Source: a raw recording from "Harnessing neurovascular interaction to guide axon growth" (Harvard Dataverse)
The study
The authors grow microvessels from human brain endothelial cells (hCMEC/D3) and brain vascular pericytes in collagen/hyaluronan gels, and study their alignment, barrier function and relation to axons. No neurons are described in this assay.

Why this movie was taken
It is one of several stage positions in one device, inferred to be a May 2017 pilot of the barrier assay (about day 6; flow or static culture unknown; thrombin not mentioned). 4-kDa FITC-dextran is perfused through the gel, outside the vessels. One confocal plane, one grey 488 nm channel: GFP pericytes and dextran share it; endothelial cells are unlabelled. Anything excluding dye would look dark; a field need not contain a lumen. 1.24 µm/pixel. 203 frames, 0 to 132.8 min, 30 s apart (about 40 s from frame 128), with pauses after frames 12, 66, 127, 173, 179, 187 and 195. Pump: unknown at first, 1 µL/min from frame 67, 3 µL/min from frame 128; perfusion onset unrecorded. Fixed contrast, gamma 0.7; up to 22% of the field saturates. Not registered; abrupt view changes at frames 125, 126, 193, 194, 198 and 199, and horizontal seams, are artefacts.

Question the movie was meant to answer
How does dextran fluorescence change over time in the gel and in any vessel lumens or cells in this plane?

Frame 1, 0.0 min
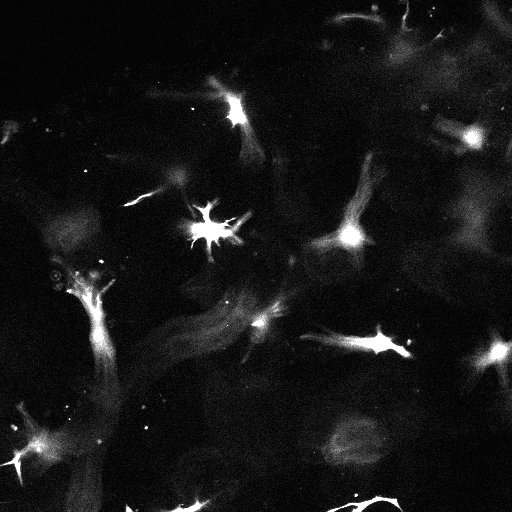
Human brain endothelial cells and brain vascular pericytes have been sharing a collagen/hyaluronan gel for about six days. In such co-cultures the endothelial cells form lumens, and pericytes extend processes along them and help stabilise their junctions. A working barrier slows small solutes from crossing between endothelial cells. The experiment tests this from the outside: 4-kDa dextran, small enough to move easily through the hydrated matrix, is delivered to the gel, so a sealed lumen should stay dark while its surroundings brighten.

At this moment little or no dextran has reached the plane, because the gel between cells is almost black. The signal is therefore mostly pericyte GFP. The pericytes are spread and branched: some are star-shaped with many short processes, others are elongated with one or two long arms, as expected of cells gripping a fibrous matrix. Broad, faint, streaked bands, one sweeping between two brighter cells, are probably pericyte bodies or sheets lying partly out of focus; they might follow vessel walls, as might the arched process at the lower edge. Neither shows a vessel, since the endothelium is unlabelled and a lumen cannot yet be told from empty gel. Only incoming dextran can reveal which spaces exclude it.

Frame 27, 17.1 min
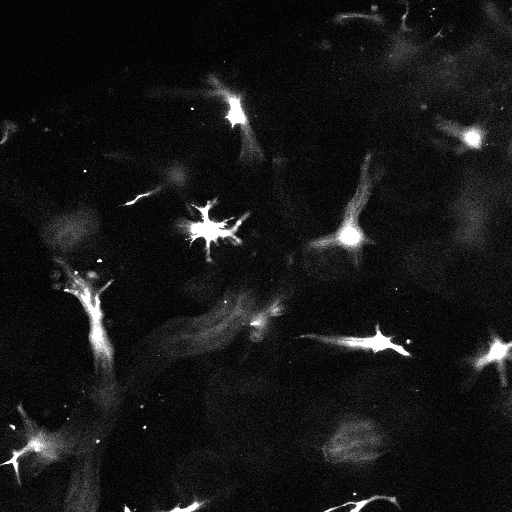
The first dextran is just reaching this plane, at its right edge. The gel there leaves its dark baseline at about 13 min on the recording clock and is clearly above it by this frame, while the left half is still indistinguishable from the start. The rise is graded, with no sharp boundary, as expected of a small tracer spreading in from a distant source; 4-kDa FITC-dextran diffuses at about 150 µm²/s in water (PMC3821608), so hundreds of micrometres take many minutes. Most of the gel is still nearly empty, so its darkness says nothing yet about barrier function, and lumens remain indistinguishable from empty gel.

The pericytes stay in place, as expected of cells anchored to matrix. Several change in clarity: the arched process at the lower edge loses about half its signal and the thin lower process beside the streaked band fades, while the GFP haze above the long left pericyte brightens and a rounded bulge beside the band becomes clearer. Opposite changes in separate cells, without any sideways movement, point to a slow change of focal depth. Retraction or blebbing of a single cell cannot be excluded, but nothing here requires it.

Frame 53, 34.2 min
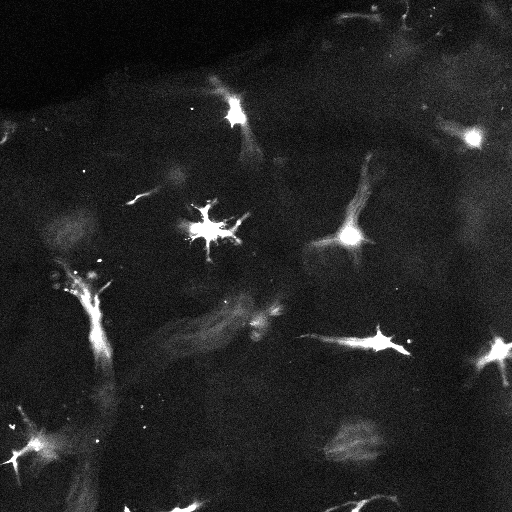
Dextran has now crossed this plane from right to left. Between the last view and this one its early rise sweeps through the gel between pericytes, reaching the right edge at about 16 min on the recording clock and the left edge at about 23 min, roughly 0.55 mm away. The sweep is a smooth gradient with no sharp front, which fits tracer arriving from beyond the right side by diffusion, perhaps helped by slow flow. Detector drift is unlikely, because the upper left corner stays almost black while the rest rises.

That corner, which I had not separated from the gel, now has a clear oblique border and contains no visible pericytes. It excludes dextran, so it could be a large lumen or channel behind a barrier, but a device wall or the edge of the gel would look the same. With the unlabelled endothelium, the border alone cannot decide.

No sharply outlined dark lumen has emerged elsewhere, though the tracer is still too faint to rule one out. The pericytes largely keep their shape. Beside the streaked band, the small cell's bulge persists, so little further change is evident there.

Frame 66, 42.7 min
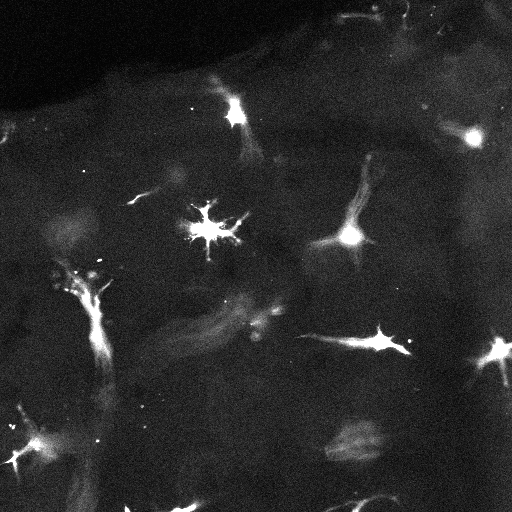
Dextran keeps accumulating in the matrix, slowly and without a front. The gel between pericytes is brighter than in the last view, and the left side, which tracer reached last, is now gaining faster than the far right. Tracer is therefore established across the whole plane, up to the border of the dark upper left corner. This gradual loading fits diffusion from a distant source, though slow interstitial flow could contribute.

The corner remains nearly black while the adjoining gel brightens, which sharpens its oblique border. Exclusion is therefore holding, but a lumen, device wall or gel edge remain equally possible. Blurred darker zones also persist at upper right and lower right. They might be dextran-poor structures near this plane, but without closed outlines they could equally be uneven matrix or shading.

Most pericytes hold their shape. Beside the streaked band, the small cell's body dims into an oblique strand and its bulge looks rounder and more separate. Slow focal drift explains this most simply, because the arched process at the lower edge also stays fainter than at the start.

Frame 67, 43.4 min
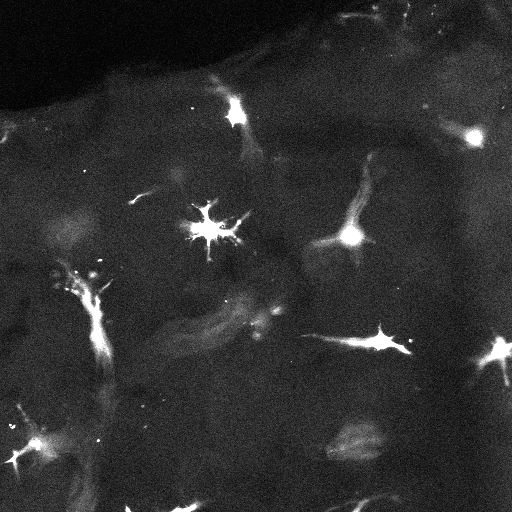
Dextran in the matrix is brighter on most sides of the pericytes, most clearly on the left, while the corner stays nearly black. These two views lie on either side of a pause of about 5 minutes, not within a minute, so the gain is simply what steady loading should add: the rate across the pause matches the rate before it. The contrast with the corner argues against a global rise in detector signal. The 1 µL/min setting begins with this view, so its effect cannot yet be judged.

The brighter matrix now reveals faint, irregular darker patches at the left edge and beside the long left pericyte's lower process. They could be unlabelled endothelial structures, dense matrix or out-of-plane shadowing; none has a closed wall that would identify a lumen.

The pericytes remain anchored. The slender process left of the star-shaped cell loses its fine tip and the small cell beside the streaked band dims a little. A small focus shift during the pause is likelier than two separate retractions.

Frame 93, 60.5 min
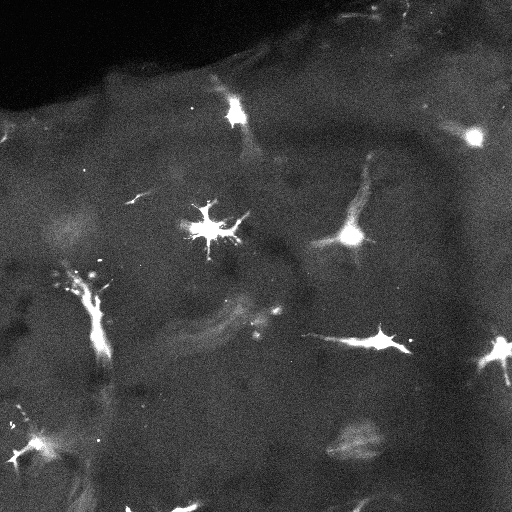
Dextran continues to accumulate smoothly in the matrix, with no front or late jump. All of this interval falls within the 1 µL/min setting, yet the gel loads at about the rate it had before, so this setting brings no detectable extra supply here. The corner stays nearly black, so its exclusion persists.

The rising tracer now works as a negative stain. The irregular patches at the left edge, at the long left pericyte's lower end and curving beside the star-shaped cell stay darker than the gel and sharpen. They could be unlabelled endothelial cells, small lumens or dense matrix; their edges are too ragged to decide. The blurred zones at upper right and right now read as one broad band with a nearly square bend. Its dimmest part stays near half the brightness of the gel beside it while both rise, which looks like shadowing by a device feature and not like a vessel, though an out-of-plane tube remains possible.

Pericyte bodies stay anchored. The lower-left cell's upper process becomes beaded, and the long pericyte's lower arm fades beside a dark patch. Local retraction is possible, but focus drift and rising background would also hide thin GFP processes.

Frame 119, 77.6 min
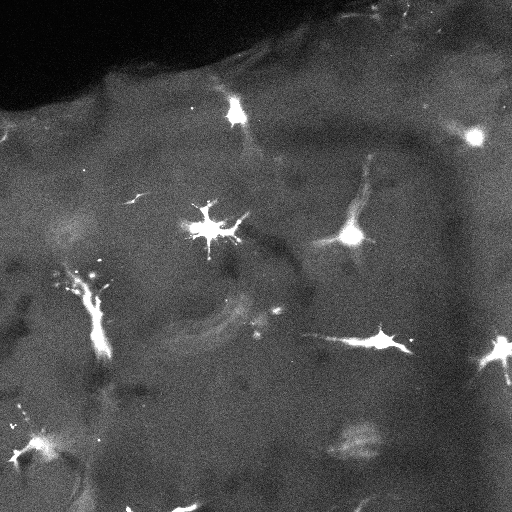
Dextran keeps loading the matrix gradually and without a front, as the gel brightens on all sides of the pericytes, while the corner beyond the oblique border still excludes it. The pace is almost unchanged over the interval, so steady supply with slow transport through the gel remains the simplest explanation.

The excluding patches have grown clearer without filling in. The plainest is a curved strand that starts at the star-shaped pericyte's right arm, with others below the long left pericyte and under the lower-left cell. A 4-kDa dextran should cross such small distances in seconds to minutes, so places that stay darker this long probably exclude tracer or are shadowed. Their position beside pericytes fits unlabelled endothelial cells or cords, but any intact cell body excludes dextran, so this does not yet demonstrate a lumen or test its barrier.

The broad, square-bent band persists unchanged in shape. The pericytes stay anchored, and the lower-left cell's beaded process goes no further, which weakens the idea of active retraction.

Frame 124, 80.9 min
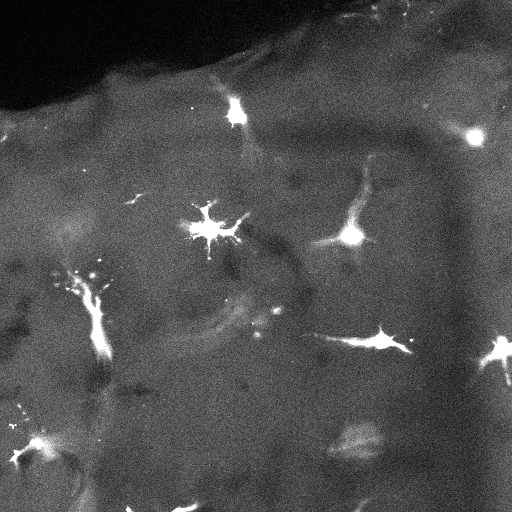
Dextran in the gel rises at the same steady pace as before, adding about 7% on the left over these two to three minutes, so supply at this setting is neither stalling nor quickening. The corner beyond the oblique border stays nearly black.

The curved strand beside the star-shaped pericyte and the patches by the long left pericyte also keep their outlines and stay darker than the gel, with no tracer creeping inward. That persistence fits intact cell bodies or cords that exclude dextran, though a sealed lumen or local shadowing would look the same over so short a time.

The pericytes remain anchored. At the long left pericyte's upper end, bead-like GFP spots keep their positions around the branched tip. They could be varicosities on processes too thin to see, or shed fragments, but nothing here shows active fragmentation. The lower-left cell's beaded process looks slightly fainter, which a small focus shift or the brighter background could explain without retraction.

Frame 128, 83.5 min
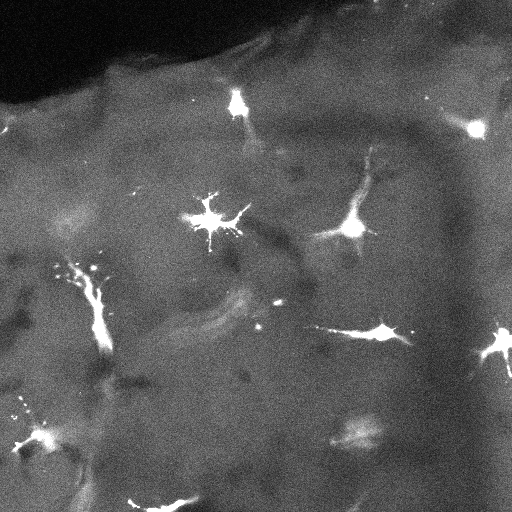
Dextran in the gel is clearly brighter on all sides of the pericytes, while the corner beyond the oblique border still excludes it. Nearly all the gain falls in a pause of almost 9 minutes just before this view, and its average rate equals the rate before the pause. It is therefore continued steady loading, not a response to the 3 µL/min setting, which only starts with this frame.

Before the pause, one frame shows a different set of branched pericytes across the whole field, and the original cells return in the next. The pericytes and gel border then sit about 7 µm from their former place and drift about 3 µm more across the pause, so this is a jump of the stage and focus, not migration. The gel evidently holds pericytes at more than one depth.

The curved strand by the star-shaped pericyte and the patches near the long left pericyte remain dark, with no tracer entering. This fits intact cell bodies, cords or sealed lumens, but still does not choose among them. The soft bulges beside the streaked band now resolve as compact GFP spots, possibly process tips or fragments, while the slender process left of the star-shaped cell fades. Focus explains these changes better than cytoplasm moving into a bleb.

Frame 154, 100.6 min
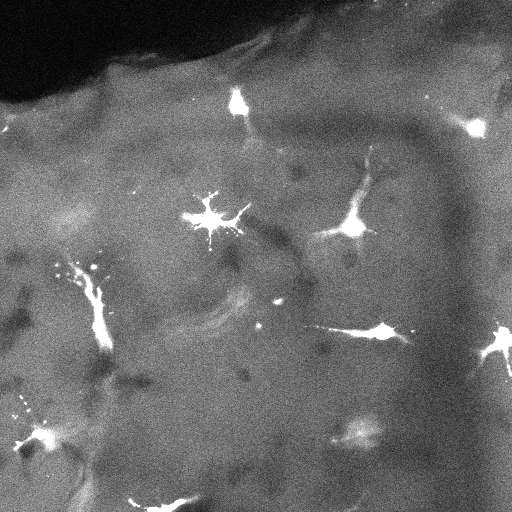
Dextran keeps filling the matrix at the 3 µL/min setting, but no faster than before. The gel brightens steadily over many minutes, most clearly on the left and toward the oblique border, with no front, and its rate of gain is the same as at 1 µL/min. The pump setting is therefore not what limits delivery to this plane; transport through the gel, or a flow path that bypasses it, may do so. The left is now brighter than the right, but part of that difference could be shading, so it does not locate the source.

The corner remains nearly black although tracer reaches its edge, so the boundary still excludes dextran or the space beyond is being washed clear; the images cannot separate these.

Small, rounded dark spots now stand out among the right-hand pericytes, alongside the unchanged curved strand. Their compact shape suggests unlabelled cell bodies, probably endothelial, rather than open lumens. None visibly fills.

The pericytes stay anchored and keep their arms. The streaked band and finest processes merely lose contrast as the background rises.

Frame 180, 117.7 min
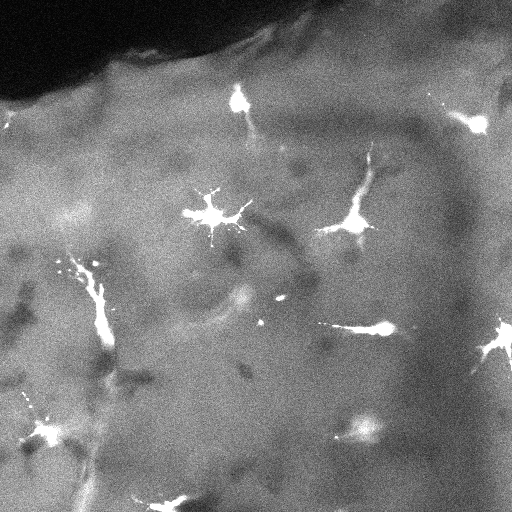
Dextran is still accumulating in the matrix at 3 µL/min, by roughly a third on the left over these 20 minutes, at a nearly constant rate and with no front. The left remains brighter than the zone beside the square-bent band. The corner stays nearly black.

None of the excluding structures visibly fills: the curved strand, the patches around the long left pericyte and the compact spots all persist, and they stay at about the same fraction of the brightness around them while the gel gains tracer. That argues against slow filling; light from dextran above and below is enough to explain their grey. A faint dark oval becomes clearer along the concave side of the streaked GFP band. The band could be a pericyte draped over an unlabelled endothelial cell or small lumen, but the oval has only a soft edge and its lining is invisible.

The spindle-shaped pericyte gradually loses its short arm and looks rounder. Retraction is possible, but other pericytes sharpen or fade as the whole field shifts by a few micrometres, so a change of plane is likelier. The long left pericyte and its bead-like spots hold their arrangement, arguing against ongoing fragmentation.

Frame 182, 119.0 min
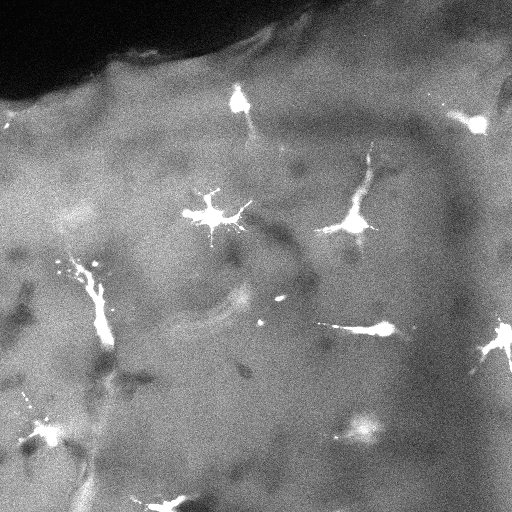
Dextran delivery to this part of the gel has just begun to quicken. Over these 80 seconds the matrix on the left gains about 7%, several times its earlier pace, while the right is almost unchanged. The change starts at about 117 min on the recording clock, nearly 40 minutes after the 3 µL/min setting began, so it is not an immediate response to that setting. The corner stays nearly black, which argues against a uniform rise in detector signal.

The curved strand and the patches around the long left pericyte keep their outlines with no tracer creeping in. So brief a hold adds little evidence about a barrier, because intact cell bodies would exclude dextran just as well as sealed lumens.

The pericytes remain anchored, and the bead-like spots around the long left cell's branched tip keep their arrangement. The streaked GFP band softens slightly, while a faint spot beyond the rounded end of the spindle-shaped pericyte becomes a little clearer. Such small, mixed changes are more likely a slight focus shift than process movement. The dark oval beside the band still has only a soft edge, so calling it a lumen remains a guess.

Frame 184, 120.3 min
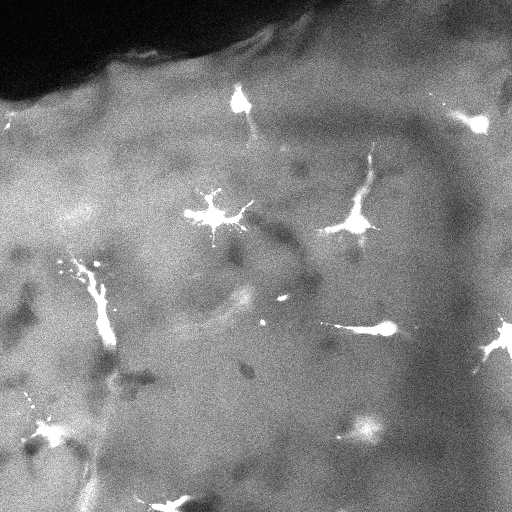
Dextran is entering the left side of the gel faster still. The matrix there gains about 10% over these 80 seconds, the central gel about half as much, and the right edge hardly anything, so fresh tracer is arriving from the left or reaching that side first through the depth. The corner stays nearly black, and the curved strand and the patches by the long left pericyte keep their outlines without filling. The pericytes and dark structures shift together by a few micrometres, so this is drift and not migration.

Partway through, a seam briefly replaces the upper third with a darker view containing other pericytes, and the original scene then returns. This is not a loss of tracer or a breach of the corner. Because the scene continues across the seam, and the diffuse haze above the long left pericyte partly resolves into sharp GFP processes there, a momentary change of focal depth is likely. If so, that haze is a pericyte above or below this plane, and the gel is populated through its depth. The darker gel could mean less dextran there or weaker signal collection, so it does not measure a gradient.

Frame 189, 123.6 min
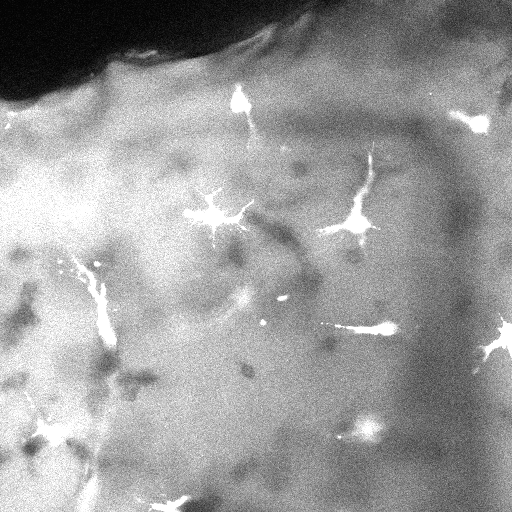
Dextran is now pouring into this part of the gel, more than ten times faster on the left than before the surge. The rise spreads from left to right: the left had quickened by about 118 min on the recording clock, the centre by about 119, and the right edge only joins in at about 120-122. This is the reverse of the first arrival, which came from the right. A sweep across half a millimetre in a few minutes, with no sharp front, suggests a fresh supply on the left spreading by flow plus diffusion. Other positions in the same device surge within minutes of this one, so the change lies in the shared supply and not in the cells of this field. What was changed is not recorded.

The corner stays nearly black, arguing against a uniform rise in detector signal. The curved strand, left-hand patches and compact spots look bolder, but their brightness keeps about the same fraction of the surrounding gel, so they exclude tracer as before. Intact endothelial cell bodies remain as likely as sealed lumens.

The pericytes stay anchored. The lower-left cell's beaded process and the GFP haze above the long pericyte are largely swamped by the bright gel, so their fading is not evidence of retraction.

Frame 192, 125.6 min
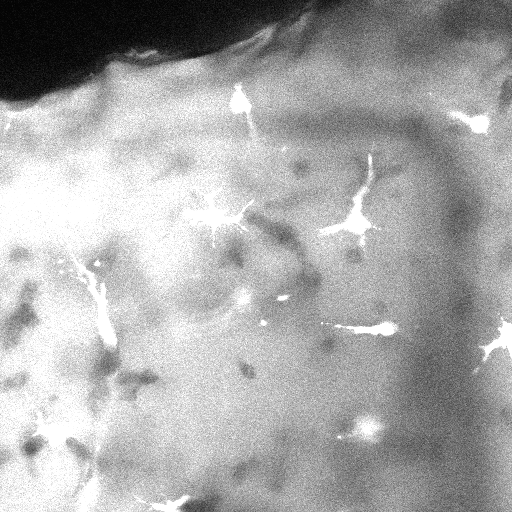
Dextran keeps pouring into the gel, and the fast rise has moved on from the left. The brightest zone, above the long left pericyte, widens toward the star-shaped cell and is now largely saturated, so its true rate can no longer be read. The central gel gains about as fast as the gel above the long left pericyte, and even the far right, beyond the square-bent band, is speeding up. The spread has no front, and diffusion of a 4-kDa tracer could carry it over a hundred micrometres in two minutes, with or without flow.

The corner stays nearly black, and the zone is brightest some way inside the gel border, which argues against tracer entering from the corner.

The curved strand and left-hand patches still exclude most dextran. By the end, small branched dark streaks beside the right-hand pericyte's long arm and paired dark bodies flanking the lower-left cell look crisper. Since nearby GFP processes change sharpness too, a slight focus shift probably reveals them. Their cell-like size and contact with pericytes suggest unlabelled endothelial cells, but no lumen is resolved. The star-shaped cell's left processes are only masked by bright gel.

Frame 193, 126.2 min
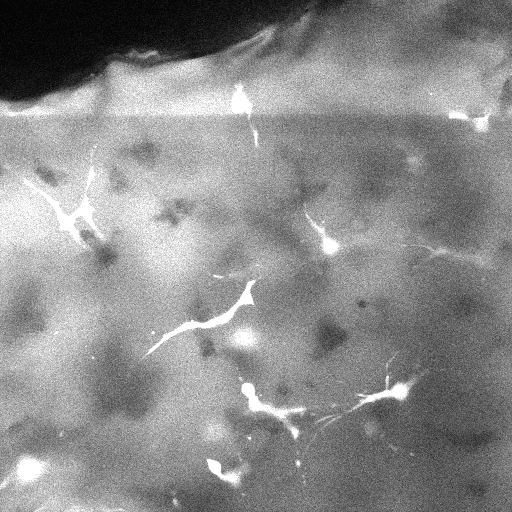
The gel holds a second layer of pericytes at another depth, and this frame captures it midway through a scan. Above the seam the original scene continues, while below it the focus has evidently moved. The two pericytes crossing the seam stay in register, and the cells below it are those seen across the whole field in a single frame about an hour earlier, displaced by little more than the drift since then. A sideways jump is therefore unlikely, and the original cells have not migrated or died.

A forked pericyte now sits sharply where the GFP haze above the long left pericyte lay, strengthening my reading of that haze as a cell out of plane. Lower down, two branched pericytes extend fine processes toward each other, though contact is unresolved.

Dextran occupies this layer too, again brightest toward the left. The sudden dimming is not tracer loss, and concentrations cannot be compared across depths. Small dark bodies beside the forked and long slender pericytes could be unlabelled endothelial cells. The left-edge patch persists only as a soft shadow, so some soft dark areas here are probably out-of-focus structures or shadowing, not lumens.

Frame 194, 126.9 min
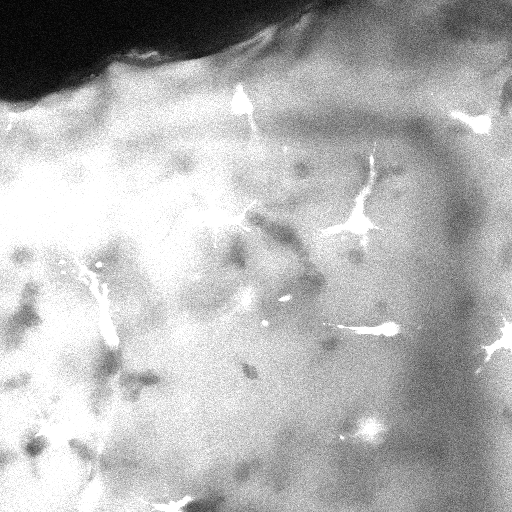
The original layer of gel is back in view with its pericytes in the same places and shapes, confirming that the second set of cells lay at another depth and nothing had moved or died.

Dextran is still arriving. In the strip near the border, imaged at this depth in both frames, the matrix brightens within about 40 seconds, while the corner stays nearly black. Compared with 125.6 minutes, the saturated zone also extends further around the long left pericyte and down to the lower-left cell, with a smooth falloff toward the square-bent band. Supply from the left or through the depth still fits, but saturation hides the true gradient.

The left-hand patches sharpen exactly where the other depth showed only soft shadows, so they are compact bodies near this plane, probably endothelial cells or short cords. They look grey, not black, but light from dextran above and below could explain that, so it does not show leakage into them.

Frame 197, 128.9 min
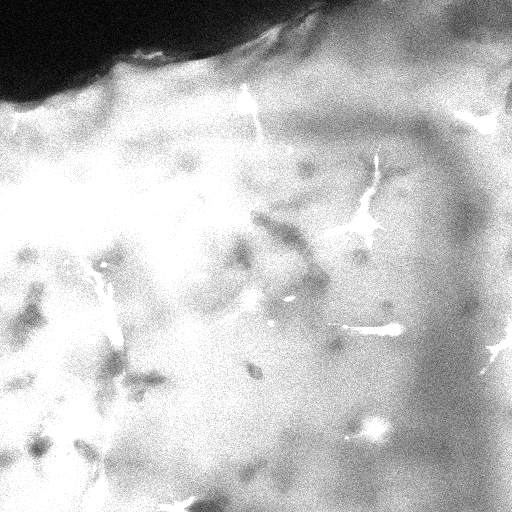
Dextran loading now reaches the right side of the gel and then abruptly slows. In the first 40 seconds the central matrix and the strip beyond the square-bent band gain faster than at any time before. After a recording pause of about a minute, the gain has dropped to well under half of that. The wave of tracer that began on the left has thus crossed the whole plane. The nearly black corner still argues against a uniform signal increase.

Gel brightens on both sides of the band while the band keeps its shape and brightens with its surroundings, staying darker by a similar proportion. This favours shadowing by something out of plane, so the low brightness near it is probably optical. The later timing of the rise on the right, in contrast, still supports a supply from the left.

The curved strand and left-hand patches remain distinct, with no clear filling. The compact body in the central gel now shows a paler centre inside a darker rim. It could be an unlabelled cell cut at a new level or a tiny lumen, but a slight focus change is enough to explain it. The pericytes drift together by several micrometres, and the star-shaped cell is simply lost in bright dextran.

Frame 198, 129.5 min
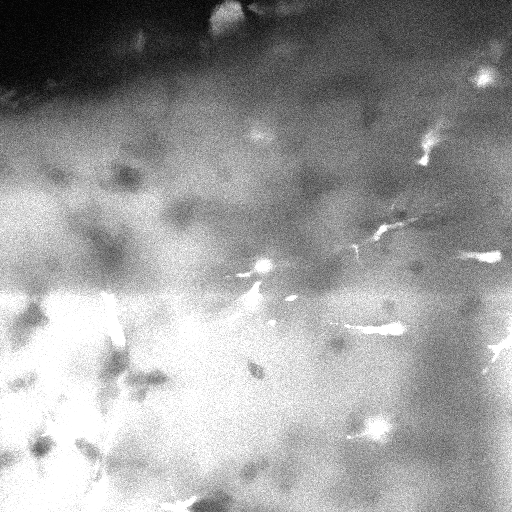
The gel is nearly steady over these 40 seconds. Below the seam, where the original layer is still imaged, dextran gains about 1% at most, the anchored pericytes keep their shapes, and the compact dark bodies stay unfilled.

Above the seam, the scan has moved to another depth, so the dimming is not tracer washout. Different pericytes appear, including a long, thin one with fine branches, while the forked cell seen at 126.2 minutes is absent. Several of these cells, near the right edge, are those that appeared briefly above the seam about ten minutes ago, in almost the same positions. This is therefore a further level of the same gel and not a sideways move. Rounded, soft dark bodies lie in this gel too; they exclude tracer like endothelial cells might, but none shows a lumen wall.

The corner remains mostly dark, but its border is diffuse, perhaps because it slopes through depth. A rounded bright body, tens of micrometres across, sits within it, so that space is not empty at every depth. It was only a faint smudge in the earlier view of this level. GFP should not have risen so much in ten minutes, so dextran-filled gel is likelier than pericytes, though the two views may differ in focus.

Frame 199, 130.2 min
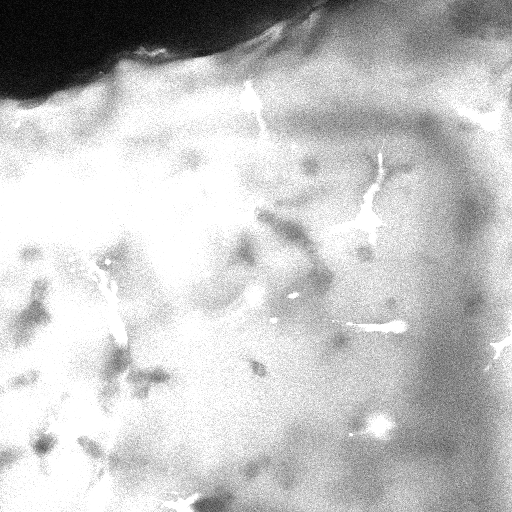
The pericyte layer first in view is back across the whole plane, with its cells anchored in place, so the dimming above the seam at 129.5 minutes was not dextran washout. Below the seam, where this layer was imaged both times, the gel shows no clear gain and the compact dark bodies stay unfilled. Loading is therefore nearly steady over 40 seconds, although saturation on the left would hide any further rise.

The curved strand now reads as a string of elongated dark bodies, probably unlabelled endothelial cells joined end to end. That would fit an early cord, but no lumen is resolved within it.

The corner is black right up to heavily loaded gel, and its border is notched and frayed, with loose bright strands. This favours a torn or folded matrix edge over a smooth vessel wall. Dextran should diffuse into still fluid there, so the space is probably swept by flow, sealed off or not fluid-filled; its darkness is not evidence of an endothelial barrier.

